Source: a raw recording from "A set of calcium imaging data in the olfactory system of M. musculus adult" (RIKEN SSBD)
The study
In vivo two-photon GCaMP imaging (Olympus FV1000) of the adult mouse olfactory system, from sensory neurons to mitral/tufted cells. The collection was made to compare activity during nasal airflow (natural breathing, artificial sniffing or continuous flow) and during odors at several dilutions.

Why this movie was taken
It is one trial of many, labelled 'bz2000', read as benzaldehyde 1:2000. The site is given as olfactory bulb glomeruli, with mitral/tufted cell dendrites as the inferred labelled structure; the GCaMP variant is not recorded. Artificial sniffing, one cycle per 0.6 s, is inferred. No stimulus or breathing trace exists; odor onset at about 43 s is inferred from other sampled trials of the series, and its end is not given. Both panels show the same 501 x 24 µm strip (0.66 µm per pixel, enlarged 3x). Top: fluorescence in gray, lightly smoothed. Bottom: dF/F against the 36-41 s mean, 4 µm blur: black no change, red +30%, yellow +80%, white +150% or more, blue -25%, cyan -50%. 253 frames, 0.111 s apart, each the mean of 3 scans, cover 36.0-63.9 s of a 70 s recording. Detector offset is not subtracted and motion and bleaching are not corrected, so brightness shifts may not be neural. The trial was not selected for its content and may be uneventful.

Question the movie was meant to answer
Does fluorescence along the strip change with the sniff cycle or around the inferred odor time, and if so where, when and in which direction?

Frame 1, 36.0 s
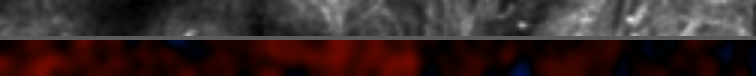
The strip crosses the input layer of the olfactory bulb, where mitral and tufted cells probably carry the GCaMP. Each of these cells usually sends one apical dendrite into a single glomerulus. There its tuft receives glutamate from sensory axons that share one odorant receptor, while periglomerular and short-axon cells shape or suppress that drive. Depolarization lets calcium into the tufts and brightens GCaMP, so each glomerulus can act as a readout of one receptor channel. Airflow alone can also drive this circuit, because many sensory neurons respond to mechanical force. The trial therefore asks how benzaldehyde, expected near 43 s, changes activity already paced by sniffing.

At this pre-odor moment the tissue is near rest but not uniform. Fine, branching processes fill several bright territories separated by dimmer gaps, as expected of dendritic tufts and neuropil. A stretch of roughly 100 µm near the middle, about one glomerulus wide and sharply bounded on one side, sits modestly above its 36–41 s mean, as does tissue toward one end, while the rest is mostly near baseline. This could be a sniff-locked calcium rise shared by sister tufts, but slow drift or movement could look the same; a single frame cannot show rhythm.

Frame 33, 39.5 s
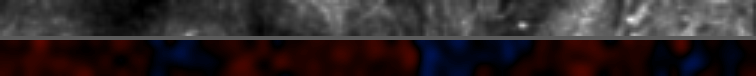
The bulb is already paced before any odor. Across the strip, GCaMP rises and falls about every 0.6 s, the inferred sniff period, with no missed cycle from 36.6 to 39.5 s. The mid-strip territory swings most, from about +7–10% to −7–9% on average, and its swing drops off at its borders, as expected if sister tufts sharing one receptor channel receive a stronger airflow-driven volley. The neighboring territory beyond the sharp border swings less than half as much.

The territories rise nearly together. The end territory moves in step with mid-strip, while the others trail it by only about 0.05 s, less than one frame. Slightly different sensory latencies could explain this; movement locked to the pump is a rival, but the tissue hardly shifts sideways and the swing differs sharply between adjacent territories.

On top of this rhythm, the far end and the block beside it carry a slower wave: low from 37.0 to 37.6 s, raised by about 10–20% at 38.4–39.1 s and near baseline again at the far end by 39.5 s. Local network fluctuation or a slow axial shift could produce it.

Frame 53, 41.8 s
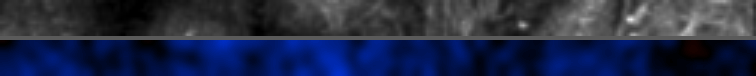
The bulb keeps cycling with the inferred sniff, still before the inferred odor time, so the broad dip at 41.8 s is one more trough and should not be read as benzaldehyde suppression. The mid-strip tufts peak at 40.2, 40.9 and 41.4 s and sink at 40.0, 40.5, 41.2 and 41.8 s, swinging between about +6% and −10% at the same 0.6 s spacing as before. The end territory follows the same cycle at about half that size.

Airflow-driven sensory input shared across glomeruli is the likely pacemaker. Timing is not quite uniform: at 39.9 s the mid-strip and end territories already dip while the block beyond the sharp border is still raised, which fits the roughly 0.05–0.08 s lag of that side plus its fading slow wave. Dim gaps change only weakly, and the dendritic pattern stays in register. Rhythmic axial movement may add to the signal, but alone it would not readily give adjacent territories different amplitudes and delays.

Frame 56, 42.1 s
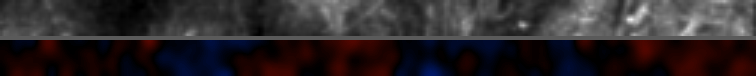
The bulb climbs out of its broad dip territory by territory, still ahead of the inferred odor time. One end recovers first, reaching its mean by 41.9 s. The mid-strip territory then passes from below to slightly above its mean between 41.9 and 42.0 s and stays there at 42.1 s. Its neighbors on both sides remain partly low, and the boundary again falls at the sharp border. The far end trails: it was near baseline at 41.8 s, dips at 41.9 s and is raised by 42.0 s.

A step this quick, confined to a roughly 90 µm block, suggests that sister tufts sharing one receptor channel receive a fresh airflow-driven volley, while adjacent channels respond later or more weakly. The far end's lag fits the phase difference suspected at 39.9 s. Movement probably still contributes, since dim gaps change too and a bright process near the far end looks fuller again, but uniform axial movement alone explains the staggered, bordered recovery poorly. Changes remain well below 30%.

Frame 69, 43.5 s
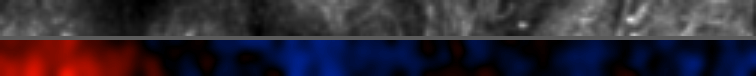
A localized calcium rise now appears in the territory at the end of the strip opposite the far end. Its tufts are at or slightly below their mean at 43.3–43.4 s but reach roughly +20% by 43.5 s across about 90 µm, while the mid-strip and far-end tissue falls just below its mean. Opposite signs make uniform brightness drift unlikely, and the dendritic pattern stays in place. Synchronous sensory input to sister tufts sharing one receptor channel is the likely cause. The timing fits benzaldehyde arriving at the inferred onset, but one frame cannot exclude a strong airflow response or local axial movement.

The dip elsewhere need not be lateral inhibition: the 0.6 s rhythm gave similar lows at 42.4 and 43.0 s, with a peak at 43.2–43.3 s, so another trough was due. The end territory is what breaks the pattern. Until now it fell together with mid-strip, whereas here it climbs during the common trough. The fall from 42.1 to 42.3 s was also one of these cycles: the mid-strip and end tufts lost about 10–13%, the third territory beyond the sharp border only about 3%, which fits channel-specific input better than movement alone.

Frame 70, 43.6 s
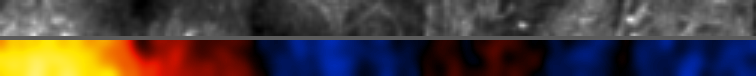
The calcium rise in the end glomerulus steepens sharply: within one 0.11 s frame its tufts climb from about +20% to roughly +85%. They brighten in the fluorescence image too, without an obvious change of pattern. That is well beyond the earlier swings, so axial movement is now a poor explanation. A synchronous volley from sensory axons, probably carrying benzaldehyde on an inhalation, is more likely; in other work, a class of tufted cells amplifies such input and feeds it forward onto mitral cells [PMC12044044].

The adjacent territory, near or just below its mean at 43.5 s, now reaches about +10–25% across some 80 µm. A less active patch partly separates the two, so this is probably a second glomerulus responding later or more weakly, though scattered light or spreading neuropil could contribute.

Farther along, the tissue stays slightly low except for a faintly raised block beside the sharp border. These lows are no deeper than earlier dips, giving no evidence of odor-driven lateral inhibition.

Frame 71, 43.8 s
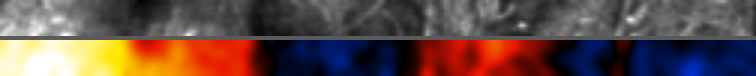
The probable odor response now recruits a third territory, just beyond the sharp border. Its tufts go from barely above their mean to about +15–35% across some 85 µm within one frame, brightening in place. The end glomerulus keeps climbing, to about +150% at its core, and its neighbor reaches roughly +30–50%.

The mid-strip territory, about 100 µm of tissue between the responders, stays slightly below its mean. Activity therefore did not spread sideways through continuous neuropil to reach the third territory. Separate receptor channels with different sensitivities to benzaldehyde, crossing threshold about 0.1 s apart, is the likelier reading; in other work, strongly driven glomeruli often respond earlier in a sniff. The neighbor's abrupt edge at the mid-strip territory also weakens the scattered-light explanation, though some spill near the end glomerulus remains possible.

The mid-strip lows have become shallower, but a sniff-locked upswing is due at this moment and brings these tufts only to about −4% instead of the +7–8% of earlier cycles. That small shortfall is too brief to call suppression; the far end is little changed.

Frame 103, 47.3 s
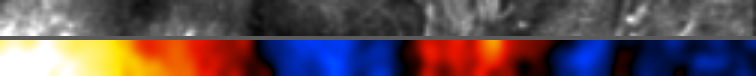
The three responding glomeruli peak within about two sniffs, then decline unequally. The neighbor tops out near +110–125% at 44.4 s. The third territory climbs with each sniff, to about +45% at 44.0 s and +90–95% at 44.5 and 45.1 s, with one bright process near +150%. By 47.3 s the neighbor has fallen to roughly +20–45%. The third territory now cycles between about +48% and +28%. The end glomerulus still reaches +150% at its core but dips between sniffs, so the sensory volleys remain separate. The end pulse now leads the mid-strip one by about 0.1 s, whereas before the odor they coincided.

A decline over seconds is probably adaptation of sensory neurons, which in other work explained most glomerular habituation to a long odor pulse [PMC4585128]; inhibition or falling odor could add.

The mid-strip territory sinks within two to three seconds to a trough average near −16%, −20 to −25% at its core, and its sniff swing shrinks too, with its dendrites in place. The block beyond the third territory drops from 46 s. Lateral inhibition is plausible, but so is loss of excitatory drive: in other work, suppressed mitral/tufted calcium nearly always came with reduced glutamate input [PMC8059884]. A narrow strip at the near edge of the far end rises briefly by about 15–20% at 44–46 s, perhaps a weakly driven channel.

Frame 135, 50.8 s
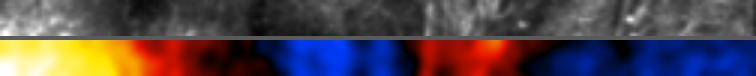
The odor-driven channels now separate by how long they hold their calcium, while every sniff still rides on top. At each inhalation the end glomerulus pulses, from troughs of about +95% down to +80% up to peaks that slip from about +138% to +120%. The third territory cycles steadily between about +25% and +45–50%, with no clear decline over six sniffs. The neighbor keeps fading: its side facing the mid-strip territory falls from about +25% to +10–15% on average, touching +5% in the trough at 50.8 s, while the other side holds near +25%, perhaps through neuropil or light from the end glomerulus. Signals this high some seven seconds after onset, renewed on each sniff, suggest continuing sensory input more than slow GCaMP decay. The unequal fading probably reflects channel-specific adaptation, although falling odor could release low-affinity channels first.

The mid-strip territory stops sinking and now cycles only between about −6% and −15%, roughly half its pre-odor swing and never reaching its old mean. This stable, clipped rhythm argues against steady bleaching. Reduced airflow drive during odor or sustained inhibition could hold it there. The block beyond the third territory and the far end also cycle; their low at 50.8 s is a sniff trough.

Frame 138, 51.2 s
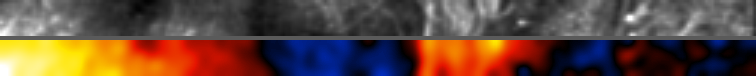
The odor-driven channels brighten again within about 0.3 s as another inhalation probably delivers its sensory volley, one of an unbroken series about 0.6 s apart. The third territory's tufts climb from about +20–30% to mostly +40–60%, brightening in place with most of the gain by 51.1 s. The neighbor follows, its side facing the mid-strip territory going from about +5% to +20%. The end glomerulus has already peaked near +120% at 50.9 s and slips below +100% by 51.2 s. Its lead of roughly 0.1 s over the mid-strip tufts recurs cycle after cycle and was absent before the odor, so a strongly driven channel probably fires earlier in the sniff. An indicator ceiling is unlikely, because these tufts were brighter during earlier odor sniffs.

The mid-strip territory and far end also rise, by roughly 8–14%, so movement or shared airflow drive may contribute. Neither uniform brightening nor axial drift easily explains the third territory's larger gain while the end glomerulus falls.

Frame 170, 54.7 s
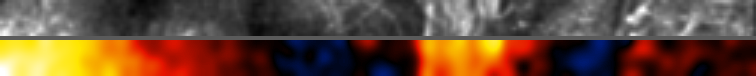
The three odor-driven glomeruli keep answering each sniff, about 11 seconds after the response began, but they differ in how well they last. The third territory repeats peaks of about +45–60% and troughs near +30% without clear decline. The end glomerulus keeps pulsing but slips slowly, its average falling from about +100% to +93% and its peaks to about +110%. The neighbor fades to roughly +10–25% even at its peaks. Continuing sensory input, balanced by adaptation and local inhibition, probably holds these levels; signs of odor withdrawal are absent.

The mid-strip territory's deficit shrinks gradually: troughs rise from about −14% to −11%, and peaks from −5% to about its old mean by 54.0–54.7 s. Its swing, roughly 10% from trough to peak, is still well below the 16% seen before the odor, so this channel remains partly suppressed or under-driven. The deficit shrinks as the end and neighbor responses adapt, which fits waning inhibition or slowly returning airflow drive. The far end's rise at 54.7 s, to about +10% on average, is one sniff-locked peak and not evidence of a new odor response.

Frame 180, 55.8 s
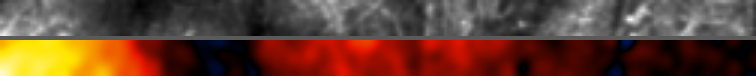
Sniff pacing continues, then several channels switch state within about two frames. The neighbor, mid-strip and third territories and the far end are higher at 54.7 s, low by 54.9–55.0 s, high at 55.3 s and low again by 55.5–55.6 s, the same 0.6 s cycle as before. The end glomerulus recovers earlier, at 55.0 and 55.6 s, as it has throughout the odor response.

The next cycle is different. At 55.7 s the mid-strip territory starts up, and by 55.8 s it jumps from about −10% to +20% across roughly 100 µm, far above any peak of the previous twelve seconds, its dendrites brightening in place. The third territory fails to make its due rise and slips from about +28% to +19%, the neighbor falls to baseline, and the block beyond the third territory rises. Thus the driven channels lose their signal as the depressed ones recover, about twelve seconds after onset. This mirror image is what departing odor would produce, with release of inhibition, rebound or returned airflow drive in mid-strip. A sudden focal shift is less likely: the tissue does not move sideways and the far end's structures keep their shape, but an axial step confined to some territories cannot be ruled out.

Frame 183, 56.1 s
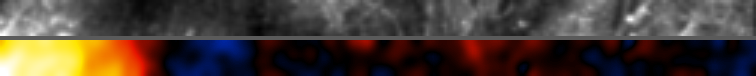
The switched channels keep following the sniff from new starting levels. Mid-strip calcium holds near +20% at 55.9 s, weakens at 56.0 s and is near its mean by 56.1 s, its dendrites dimming in place. This peak and trough come about one sniff after those at 55.3 and 55.5–55.6 s, so the rhythm was not broken; its baseline stepped up, since this trough is near zero instead of about −10%. The end glomerulus dips to about +72%, then climbs past +100% by 56.1 s as the rest falls, again early in its cycle.

The neighbor misses its peak altogether and sinks to roughly −5%, while the third territory slides to about 0 to +15%. The weaker odor-driven channels are therefore losing their drive just as the depressed mid-strip tufts recover. Departing odor explains both together. The end glomerulus does not yet fade, perhaps because its receptors are sensitive enough to respond to what lingers in the nose. An axial step remains possible but would have to lift one territory and drop those on both sides while leaving the far end in place.

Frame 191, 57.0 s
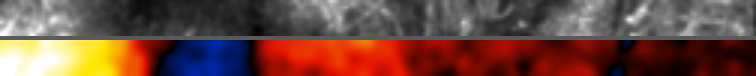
The mid-strip glomerulus has settled into a stronger, sniff-paced state. Its tufts climb from near their mean at 56.1 s to about +27% at 56.5 s, fall to roughly +7% at 56.8 s and reach about +30% by 57.0 s, brightening and dimming in place. The swing of 20% or more is about twice that during the odor and slightly larger than before it, around a baseline now raised instead of lowered. That overshoot fits rebound or release from inhibition, with repeated airflow-driven volleys on top; in other work, some mitral/tufted cells respond to a drop in odor concentration [PMC6397952].

The end glomerulus also strengthens, from about +72% at 55.9 s to about +130% at 56.8 s, with its core near +150%, and it rises well ahead of the mid-strip peaks. A channel freed from shared inhibition while sensitive receptors still meet residual odor could do this. The block beyond the third territory joins the raised state at about +16%, and the far end swings weakly just after mid-strip.

The neighbor slides to about −10% with little clear rhythm, so it may have lost its drive, be adapted or be inhibited after its strong response. A focal step stays possible, though the dendritic pattern keeps its place.

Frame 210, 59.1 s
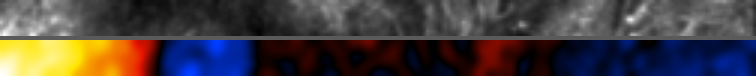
The odor-driven output of the end glomerulus now weakens while sniff-paced activity continues. It pulses at about +125–130% at 57.4, 58.0 and 58.6 s, then reaches only about +100% at 59.1–59.2 s. All these peaks fall when the mid-strip tufts are low, so similar phases are being compared and the decline is real. Departing odor is likely, and adaptation could add.

The mid-strip tufts keep cycling around a raised baseline that slowly subsides: peaks of about +27% at 57.6 s, +26% at 58.3 s and +22% at 58.8 s, with troughs slipping from +6% to +3%. The size of the swing hardly changes, so each airflow volley probably stays as strong while the rebound beneath it wanes.

The third territory, still raised at about +18% at its peaks near 57.8 and 58.3 s, loses most of this by 59.1 s, keeping only a patch near +15%. The neighbor deepens slowly to about −15% without clear rhythm. Lost sensory drive or inhibition after a strong response could explain both. A slow focal drift is a rival for the gradual part.

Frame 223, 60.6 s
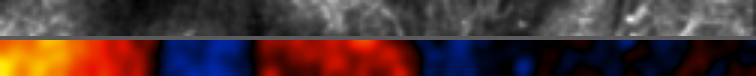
The end glomerulus keeps losing odor-driven calcium while the mid-strip glomerulus goes on answering each sniff. With mid-strip tufts low at both 59.1 and 60.4 s, about two inferred sniffs apart, the end glomerulus falls from about +97% to +64%. With them high at 59.4 and 60.6 s, it also falls. Departing odor or adaptation could each explain this phase-matched decline.

Mid-strip tufts peak near +20% at 59.5 and 60.0 s and +18% at 60.6 s, returning to within a few percent of their mean between, with their dendrites in place. The swing of about 17% is close to its pre-odor size, so repeated sensory volleys probably still arrive, while the raised baseline beneath them continues its slow decline. The far end and the block beside it rise at 59.6 and 60.1 s, again lagging slightly.

The neighbor stays near −10 to −17% with only a faint rhythm, which argues against whole-field movement alone. The third territory drops out of its raised state between 59.0 and 59.7 s and settles near −4 to −8%, losing its last odor-related signal more than three seconds after mid-strip reversed. This delay fits a channel coasting on residual odor; inhibition or a slow focal drift are alternatives.

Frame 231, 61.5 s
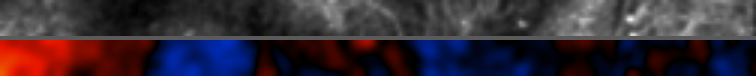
One more sniff cycle passes through the bulb while the end glomerulus keeps losing its odor-driven calcium. Mid-strip tufts fall from about +18% at 60.6 s to near their mean at 60.9–61.0 s. They regain roughly +18% at 61.2 s and are low again by 61.5 s, an interval matching the inferred sniff. The end glomerulus rebounds to about +55% at 61.0 s, before the mid-strip tufts. The far end is still low at 61.1 s and raised only by 61.4 s. This end, mid-strip, far-end order is hard to explain by uniform movement; it supports channels answering each inhalation at different latencies.

At matched mid-strip troughs, the end glomerulus drops from about +40% at 60.9 s to +24% at 61.5 s. Its sensory drive is probably waning through departing odor or adaptation, while airflow-paced input persists. The neighbor remains near −10 to −17% even as the end glomerulus fades, which argues against lateral inhibition scaled to that glomerulus. Lost or adapted sensory drive fits better, with slow focal drift still possible.

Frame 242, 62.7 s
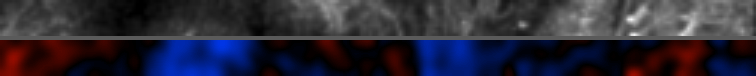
The end glomerulus has lost nearly all of its odor-driven calcium at the trough of its cycle, while sniff pacing goes on around it. Its tufts still pulse, but each peak is lower: roughly +35% at 61.7 s, then +30% at 62.2 s. At matched mid-strip troughs it falls from about +24% at 61.5 s to +18% at 62.1 s and +7% by 62.7 s. Departing odor is probable, though adaptation could do the same.

The mid-strip tufts reach about +15% at both 61.9 and 62.5 s, about 0.2 s after the end glomerulus peaks. They keep a swing of about 16%, the same as before the odor, as the odor response collapses, so airflow probably drives them. Their raised baseline has nearly gone, in parallel with the end glomerulus. The far end rises at or just after the mid-strip peaks, and part of it outlasts them at 62.7 s.

The neighbor stays near −10 to −17% although the end glomerulus is almost back at baseline. This weakens inhibition driven by that glomerulus and favors lost or adapted drive, or slow focal drift.

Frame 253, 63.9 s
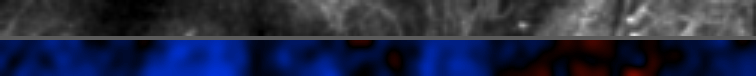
The end glomerulus makes one last clear calcium pulse and then returns to its pre-odor level, about 20 seconds after its response began. Its tufts climb from about +7% at 62.7 s to roughly +16% at 62.8–62.9 s. About one sniff later, at 63.5 s, they stay near their mean, and by 63.9 s they fall slightly below it. That shallow low resembles pre-odor dips and is not evidence of inhibition. Departing odor remains probable, since adaptation alone would have to silence this channel while the others keep responding.

The mid-strip tufts still reach about +12% at 63.0 s and +9% at 63.7 s, with lows of about −5% between and after, so airflow-driven input probably persists and the baseline is almost back to its pre-odor level. The far end rises with or just after them. The neighbor (−12 to −20%) and third territory (about −10%) show no recovery as the odor response ends. Lost or adapted sensory drive could leave these former responders below their starting level; bleaching or a slow focal change could add, because no reference channel reports either.

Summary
Each glomerulus gathers sensory axons sharing one odorant receptor onto mitral/tufted tufts, probably the source of the GCaMP signal, while local interneurons shape the drive. From 36 to 43.3 s, the whole strip pulsed every 0.6 s, most strongly in mid-strip (about ±8%), probably through airflow-driven input plus some movement. At 43.5–43.8 s, three territories were recruited in sequence: the end glomerulus, its neighbor, then a third beyond the sharp border. They peaked around 44.0–45.1 s (end at or above +150%, neighbor about +110–125%, third about +95%), still pulsing with each sniff. The mid-strip territory between them sank to an average near −16% in its troughs, with half its former swing. The neighbor and third then faded to a lower, sniff-modulated level. At 55.7–55.9 s the pattern reversed: mid-strip jumped to about +20–30% with full-size cycling, while the neighbor and third lost their signal, the neighbor settling at −10 to −20%. The end glomerulus strengthened until about 57–58 s, then declined, giving its last clear pulse near 62.8 s. Mid-strip cycling continued to the end as its raised baseline subsided.

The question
The movie answers most of it.

Odor time: Yes. Tufts rose sharply in place at 43.5–43.8 s, in three discrete territories and well beyond pre-odor swings, while mid-strip fell. About 12 s later these changes reversed together, as expected if odor delivery ended near 55.7 s. Without a stimulus trace, and with one trial, both attributions are probable, not proven.

Sniff cycle: Yes, at the inferred period. A 0.60 s rhythm runs through the whole film, before, during and after the odor response, upward from trough to peak. It dominates the fast fluctuation in mid-strip, the end glomerulus and the far end, and is weakest in the neighbor after 56 s. Its amplitude differs abruptly between adjacent territories, which favors neural input over movement alone. No breathing trace confirms the phase.

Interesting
1. Odor-dependent timing. Before the odor, the end glomerulus and mid-strip pulsed together (within about 0.02 s). During it the end glomerulus led by about 0.1 s, and after 56 s by about 0.15–0.3 s, while the third territory and far end kept trailing mid-strip by roughly 0.05 s. Odor input arriving earlier in the sniff than airflow input could cause this. Confident of the shift, less of the cause, since lags are averages finer than one frame. Test with faster imaging, a recorded sniff trace and several dilutions.

2. Mid-strip suppression and overshoot. This territory lost both baseline and sniff swing while its neighbors responded, then overshot near 55.7 s as they fell. Lateral inhibition with rebound would fit; reduced sensory drive is an alternative, because suppressed mitral/tufted calcium elsewhere nearly always came with reduced glutamate input [PMC8059884]. The tissue stayed in register across the reversal, so a focal step is less likely, though not excluded. Moderate confidence. Test with a structural red label, repeated trials, glutamate imaging and local GABA-receptor block.

3. Unequal persistence. The end glomerulus stayed active for almost 20 s, some 7 s beyond the probable odor end, while its neighbor faded much earlier and then fell below its starting level. Receptor affinity, lingering odor or adaptation of sensory neurons could differ between channels. Confident of the difference, less of the cause. Test with measured odor concentration, varied pulse lengths, and calcium or glutamate-release imaging of sensory terminals.

